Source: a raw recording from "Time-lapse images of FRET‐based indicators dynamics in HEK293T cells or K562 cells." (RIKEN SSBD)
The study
Clustered protocadherins are cell-surface adhesion proteins involved in neuronal self-recognition. Two separately transfected HEK293T populations, one carrying a FRET donor and the other an acceptor on the protocadherin ectodomain, were mixed and imaged 24 h later (Olympus FV1000 confocal, 60x, one plane).

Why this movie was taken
It is one of a set of one-minute close-ups of single donor-acceptor contacts comparing original with optimized linkers and matched with mismatched pairs. This is a matched pair with optimized linkers: mouse γB2 with mTurquoise2 in EC1 (donor) and γB2 with Venus in EC5 (acceptor), both lacking the intracellular domain. Top, cyan: donor, 405 nm excitation. Bottom, yellow: acceptor excited directly at 515 nm, not a FRET channel. Both panels show the same 27.6 x 7.2 µm field. 60 frames, about 1.05 s apart, 0 to 62.2 s. Between frames 10 (9.5 s) and 11 (10.6 s) a brief full-power 515 nm pulse was aimed at an undrawn 2.8 µm circle, about 19% from the left and 25% from the top of each panel. Fixed contrast per channel, light smoothing, 3x enlargement; no drift or fading correction. In this assay, donor brightening in the bleached spot indicates FRET there.

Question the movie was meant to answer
Does donor signal in the targeted spot change after the acceptor-bleaching pulse, and how do both channels behave there and elsewhere over the minute?

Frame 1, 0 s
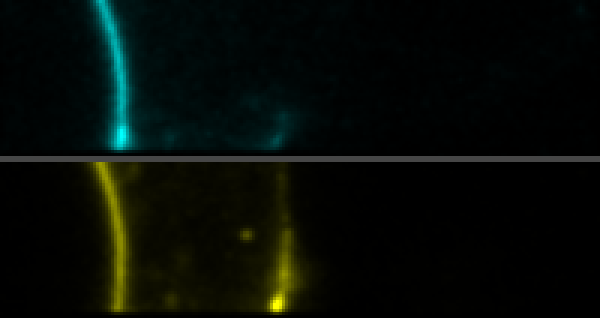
Two HEK293T cells have joined through the ectodomains of γB2 protocadherin. In crystals, γB2 pairs as an antiparallel dimer through EC1-EC4, with EC1 against EC4 (PMC5106212). That geometry should bring mTurquoise2 in EC1 of one cell close to Venus in EC5 of its partner, so Venus could drain energy from the donor. Cis pairing near the membrane can link such bonds into arrays: in HEK293 contacts the related γB4, when it lacks its intracellular domain, forms an ordered zigzag (PMC11830823). Without that domain the proteins cannot signal through it, and for many isoforms its removal improves surface delivery.

The contact is already established: donor and acceptor follow the same continuous, curved line, as expected if both cells have concentrated γB2 there. Donor is densest toward the lower end, where Venus shows no matching peak, so the local ratio varies. The Venus-expressing cell probably lies to the right of this contact, because Venus fills that interior faintly and a second membrane there carries mostly Venus, with a bright spot and only weak donor signal. The donor cell presumably faces it, though little donor is seen inside it. A Venus punctum between the two membranes is probably a trafficking vesicle, and a fainter patch about 2.4 µm from the contact carries both labels.

Overlap alone cannot prove nanometre proximity. The coming pulse will destroy Venus on the upper contact; if trans-bound Venus is quenching mTurquoise2, donor there should brighten, while the unbleached contact provides a comparison.

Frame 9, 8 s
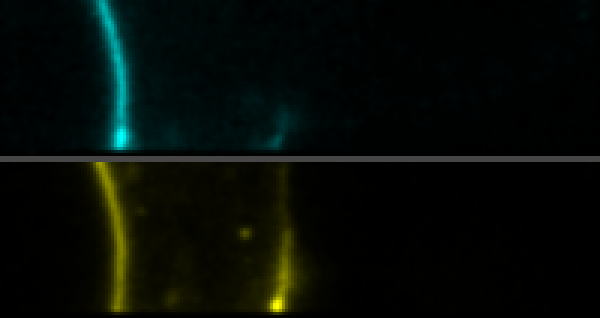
The γB2 contact holds steady for these eight seconds, giving a baseline before the pulse. Both proteins keep the same curved line, and the donor-rich patch at its lower end neither spreads nor shifts, so the two membranes are staying together without visible remodelling. That fits a trans-bonded array, though a steady pattern cannot show whether individual molecules are fixed or exchanging. Donor along the contact varies by only a few percent and Venus fades slowly, by a little under a tenth, so a sudden donor rise after the pulse would be hard to blame on drift or contact movement.

Inside the presumed Venus-expressing cell, the Venus punctum moves only about 0.1 µm, so if it is a vesicle it is probably tethered or confined rather than riding a motor. A fainter Venus punctum is distinguishable just inside the contact from about 1 s and then stays within about 0.2 µm of that place, without donor. It may be a vesicle settling into the focal plane or one held beside the membrane; its origin is not visible.

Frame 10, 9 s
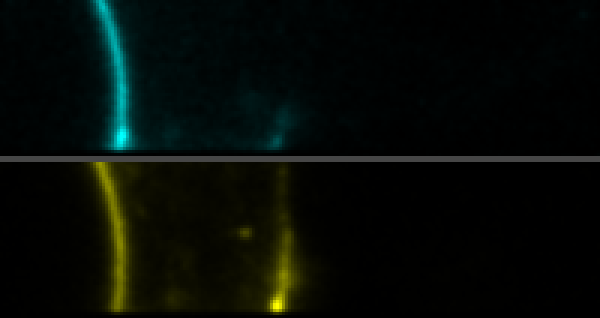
The γB2 contact is still unchanged in this last view before the pulse. Donor and Venus keep the same curved course and similar brightness along it, and the donor-rich patch stays at the lower end. The upper contact, where Venus is about to be bleached, therefore goes into the test with no donor rise already under way. If mTurquoise2 there is being quenched by trans-bound Venus, its present brightness is the partly quenched level, and the lower contact remains the unbleached reference.

The larger Venus punctum inside the presumed Venus-expressing cell holds its place to within a fraction of a micrometre, still consistent with a confined vesicle. The fainter one beside the contact is also still there, about as distinct as over the previous seconds, so nothing suggests that it has fused with the membrane or left.

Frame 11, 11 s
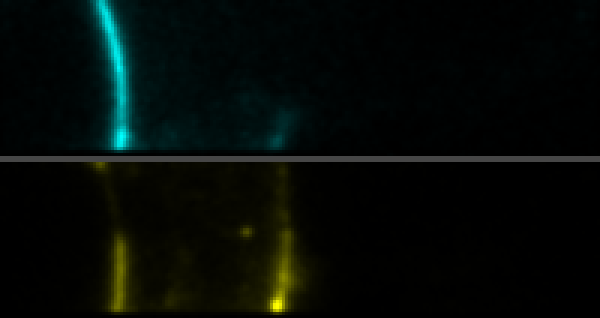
Destroying Venus on the upper contact has released mTurquoise2 from quenching, the response expected if γB2 ectodomains from the two cells are bound in trans within nanometres. Venus in the heart of the target falls to about 15% of its level, while donor along that same stretch brightens by close to 40%, which would correspond to an apparent FRET efficiency near 28%. The lower contact loses only about a tenth of its Venus to the skirts of the pulse and gains about 4% in donor, and the second membrane is essentially unchanged, so a focus shift or general fluctuation is unlikely. YFP variants can photoconvert to a cyan-emitting form, and yellow light alone has raised CFP by 10-15% (PMC3072413). In two mismatched pairs of this set, however, a pulse that removed as much Venus raised donor by only about 7%, so such effects can explain only a small part of the rise here.

The bleached gap is graded over about a micrometre at its lower border, with Venus still present above and below. That slope probably reflects mainly the edge of the pulse; this one frame cannot separate it from fast mixing, which later frames will test. The larger Venus punctum, outside the target, persists. The faint one beside the contact lay just within the target and was bleached with it.

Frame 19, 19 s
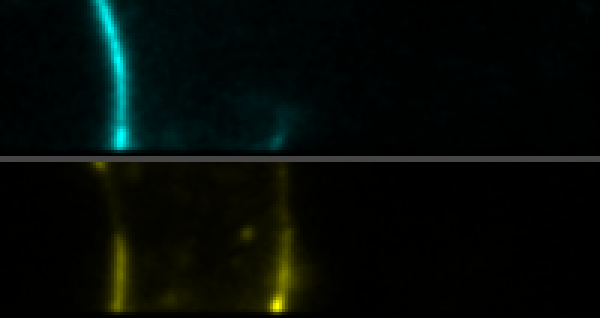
The γB2 array is holding its molecules in place: nine seconds after the pulse, Venus has not visibly refilled the bleached stretch, and its lower border remains about as sharp and in the same position. In other cells, a freely diffusing membrane protein, at roughly 0.1 µm²/s or faster, would have blurred that border by a micrometre or more. Most Venus-tagged γB2 is therefore probably held by trans and cis bonds. Because these proteins lack the intracellular domain, that restraint need not come from cytoplasmic anchoring through it.

Along the same stretch mTurquoise2 stays bright, as expected if its bound partners now carry dead Venus and few fluorescent ones replace them. The sustained gain argues against a passing fluctuation, although a stable Venus photoproduct would also persist. The lower contact keeps its Venus and its donor-rich patch without a comparable donor rise. The larger Venus punctum barely moves, still fitting a confined vesicle.

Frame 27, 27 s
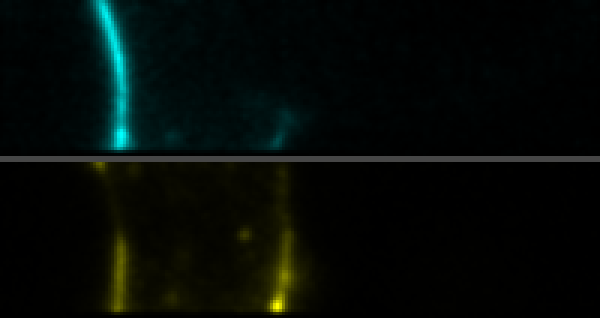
The γB2 array still has not exchanged its bleached molecules: about 17 seconds after the pulse, the Venus gap stays open and its lower border has neither moved nor visibly softened. Spread of less than about half a micrometre over this time would put effective diffusion of most Venus-γB2 near 0.01 µm²/s or below, which strengthens the case for molecules locked by trans and cis bonds. mTurquoise2 along the gap remains bright, so its quenching has not returned. The lower contact keeps about four-fifths of its pre-pulse Venus, the loss being partly the pulse's skirts and partly imaging, and keeps its donor-rich patch.

Inside the presumed Venus-expressing cell, the faint Venus patch near the lower edge of view still overlaps weak donor signal, as it has in both channels since the first frame. Its donor stands well above the surrounding interior, so this is a lasting structure holding both labels rather than noise. It could be an endosome carrying γB2 from both cells, pulled in earlier as a bound pair, or a fold of membrane, but no uptake is seen. The larger Venus punctum shifts only about 0.1 µm and lacks clear donor, still fitting a confined vesicle.

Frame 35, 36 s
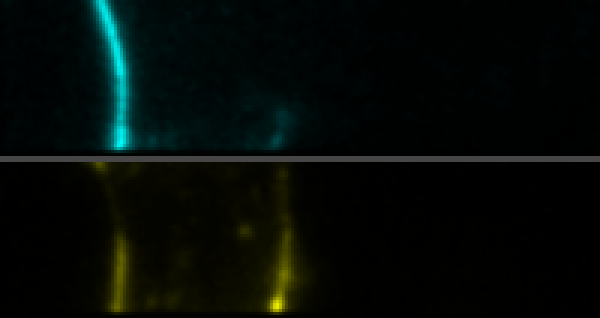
The γB2 array still holds its bleached molecules in place: about 26 seconds after the pulse, Venus has not visibly refilled the gap, and its lower border keeps its position. mTurquoise2 there remains bright without a clear return of quenching, so fresh Venus partners have not replaced the bleached ones in appreciable numbers.

Inside the presumed Venus-expressing cell, the faint patch carrying both labels stays where it was, about 2.4 µm from the contact. At 35 s a second faint pair appears nearer the contact, roughly 1.5 µm away, with donor and Venus rising in the same frame. Venus bleed-through is an unlikely source of the donor signal, since the brighter Venus punctum lacks clear donor. Endosomes holding γB2 from both cells are one possibility; a membrane fold entering the focal plane is another. Neither patch is seen leaving the contact. The larger Venus punctum shifts about 0.2 µm, still consistent with confinement.

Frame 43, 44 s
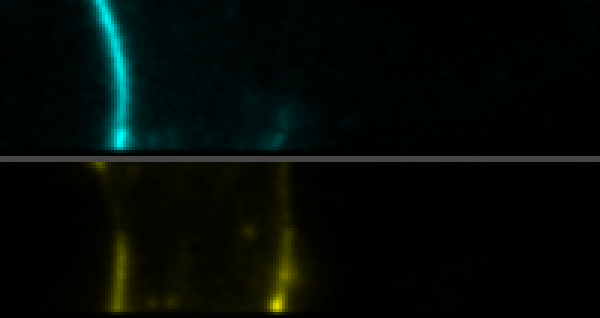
The γB2 array still shows no visible exchange. About 34 seconds after the pulse, the Venus gap stays open and its lower border is in the same place, which tightens the limit on effective diffusion of most Venus-γB2 to roughly 0.005 µm²/s or below. mTurquoise2 along the gap stays bright, so quenching has not returned. The lower contact has faded to a little over 70% of its pre-pulse Venus while its donor has crept up by about 5%, as a slow release from quenching under the imaging light would produce; its donor-rich patch stays.

Inside the presumed Venus-expressing cell, the two faint patches carrying both labels behave differently. The farther one persists near 2.4 µm from the contact, while the nearer one fades in both channels by about 40-43 s and returns at 44 s in the same place. Independent noise would not link the channels this way, so both labels probably sit on one structure, an endosome or membrane fold, drifting through the focal plane. No travel away from the contact is seen, so uptake remains a guess. The larger Venus punctum shifts only 0.1-0.2 µm and dims at 44 s, possibly slipping out of focus.

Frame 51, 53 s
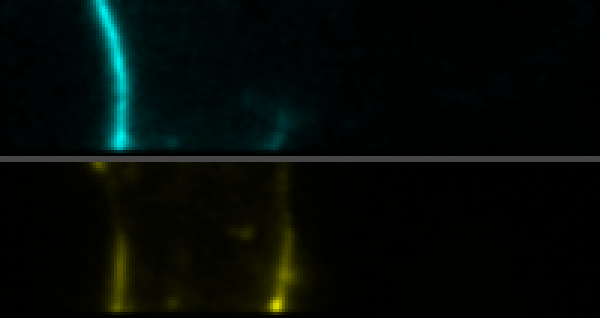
The γB2 array keeps its bleached molecules in place 43 seconds after the pulse. Venus does not visibly refill the gap, whose lower border stays put, and mTurquoise2 beside it remains bright, so there is still no sign of new fluorescent acceptors re-establishing quenching. The lower contact has faded to about two-thirds of its pre-pulse Venus, and its donor is now about 8% up, again the direction expected if imaging is slowly removing trans-bound acceptors. The donor-rich patch stays but does not share that gain.

The larger Venus structure changes inside the presumed Venus-expressing cell. It stays compact until about 50 s, hints at a tail at 52 s, and by 53 s is drawn out for roughly 1 µm toward the contact, without clear donor. An endosome extending a tubule is one possibility, which would make a simple vesicle less apt; a second vesicle appearing alongside is another. One clear frame cannot decide.

The nearer dual-labelled patch fades in both channels after 45 s and does not return, while the farther one persists. This again fits structures leaving focus independently, with no uptake event seen.

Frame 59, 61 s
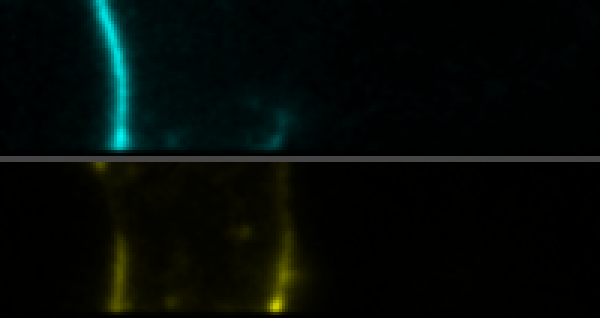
The γB2 array ends the minute without visible refilling: some 51 seconds after the pulse, the Venus gap remains open, and its lower border has softened and shifted by no more than about 0.15 µm, which puts effective diffusion of Venus-γB2 near 0.001 µm²/s. mTurquoise2 beside it is still about 35% above its pre-pulse level. Bleached acceptors therefore seem to stay with their partners, keeping those donors unquenched. This does not mean each bond lasts a minute; in a dense array, a released molecule could rebind nearby before it diffuses away. In the lower contact, donor has risen by nearly a tenth as a third of the Venus faded. Two mismatched pairs of this set lose as much target Venus to the pulse, yet keep no donor gain there and show no such creep elsewhere, so matched FRET is the best reading.

The drawn-out Venus structure is compact again by 54 s, briefly brighter, and stays mostly so until about 58 s, then extends toward the contact at 60-61 s, fainter. The 53 s extension was thus brief, so a stable tubule is unlikely; a flexing endosome or a small neighbour passing through focus would fit. The farther dual-labelled patch persists without travelling.

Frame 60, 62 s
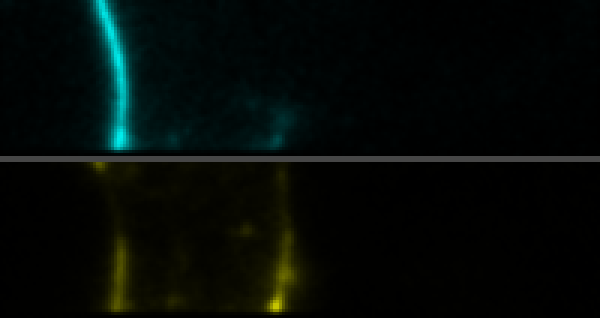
The γB2 array does not visibly change in the last second. The Venus gap is still open with its lower border almost where the pulse left it, mTurquoise2 beside it is still bright, and the lower contact keeps both labels, though its Venus has faded by about a third, and its donor-rich patch. The movie's answer is therefore a strong donor rise in the bleached stretch, lasting about 52 s, with only a slow gain of nearly a tenth in the unbleached contact. This fits matched γB2 ectodomains held in trans within FRET range, in an array where too little fluorescent Venus arrives to restore visible quenching.

Inside the presumed Venus-expressing cell, the larger Venus structure is dim and still drawn out toward the contact, as it was a second earlier. The extension at 53 s has thus recurred on the same side for at least two frames, so chance flicker explains it less well than a flexing or tubular endosome or a small neighbour moving in and out of focus; the dim signal cannot separate these. The farther dual-labelled patch stays where it was, faint in both channels, so its origin by uptake from the contact remains untested.

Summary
Two HEK293T cells meet along a curved membrane contact where γB2 ectodomains are concentrated, with mTurquoise2 on one cell and Venus on the other. γB2 binds antiparallel through EC1-EC4 (PMC5106212), which should bring donor EC1 near acceptor EC5, so Venus can quench mTurquoise2. From 0 to 9.5 s the contact was steady. By 10.6 s the pulse had removed about 85% of Venus from the upper contact, and mTurquoise2 brightened by nearly 40% along that stretch, as expected if it had been losing energy to trans-bound Venus.

To 62 s the donor stayed bright, about 35% up at the end, and the Venus gap stayed open with its lower border shifting no more than about 0.15 µm. Most Venus-γB2 therefore did not visibly mix along the contact, probably because trans and cis bonds restrain it without the intracellular domain. The lower contact lost about a third of its Venus, first to the skirts of the pulse and then gradually, probably to imaging, while its donor crept up by nearly a tenth. A Venus punctum inside the presumed Venus-expressing cell stayed local and was drawn out toward the contact at 53 s and again at 60-62 s.

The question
Yes: donor signal rises in the targeted stretch, and the movie answers this clearly. Between 9.5 and 10.6 s, Venus there nearly vanishes while mTurquoise2 brightens; the frames at 27, 53 and 62 s show both changes persisting. Elsewhere, the second membrane shows no donor gain and the lower contact only a 4% step, growing to about 9% as its Venus fades, which argues against a focus shift and fits slow release from the same quenching.

The molecular reading is well supported by the rest of the set. Two other matched γB2 contacts rise by about 45% and 50%, whereas two mismatched pairs rise by only about 7% at the pulse and lose even that within about half a minute, so a Venus photoproduct can explain little of this rise. The apparent FRET efficiency is near 28%, uncorrected for remaining Venus or for such a photoproduct. This single contact cannot compare linkers.

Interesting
1. The bleached border hardly spreads for about 52 s, giving effective diffusion near 0.001 µm²/s and suggesting a nearly immobile array. The related γB4 without its intracellular domain forms ordered zigzag arrays in HEK293 contacts, while the full-length protein does not (PMC11830823). I am fairly confident of slow exchange, less so of its cause, since gradual Venus fading could hide slight recovery. Longer recovery after bleaching, with trans- or cis-interface mutants and non-contact membrane, would test it.

2. A faint patch carrying both labels sits about 2.4 µm from the contact, inside the presumed Venus-expressing cell, through the whole movie; a second, nearer one appears only at 35-38 s and 44-45 s. They could be endosomes holding γB2 from both cells, or membrane folds. I am confident that both labels are present, not of their origin, because no uptake was seen and these constructs lack the cytoplasmic region that in γA3 carries an endolysosome-sorting motif (PMC4660814). Z-stacks, endosome markers and blocked endocytosis would help.

3. The donor-rich patch at the lower contact has no matching Venus peak, and its donor does not rise as Venus there fades by about a quarter. That leans toward unpaired donor γB2 or folded donor-cell membrane, although its brightest pixels are clipped. I am confident of the mismatch, less of its cause. Bleaching Venus there, with a donor-lifetime map and a membrane dye, would separate these.

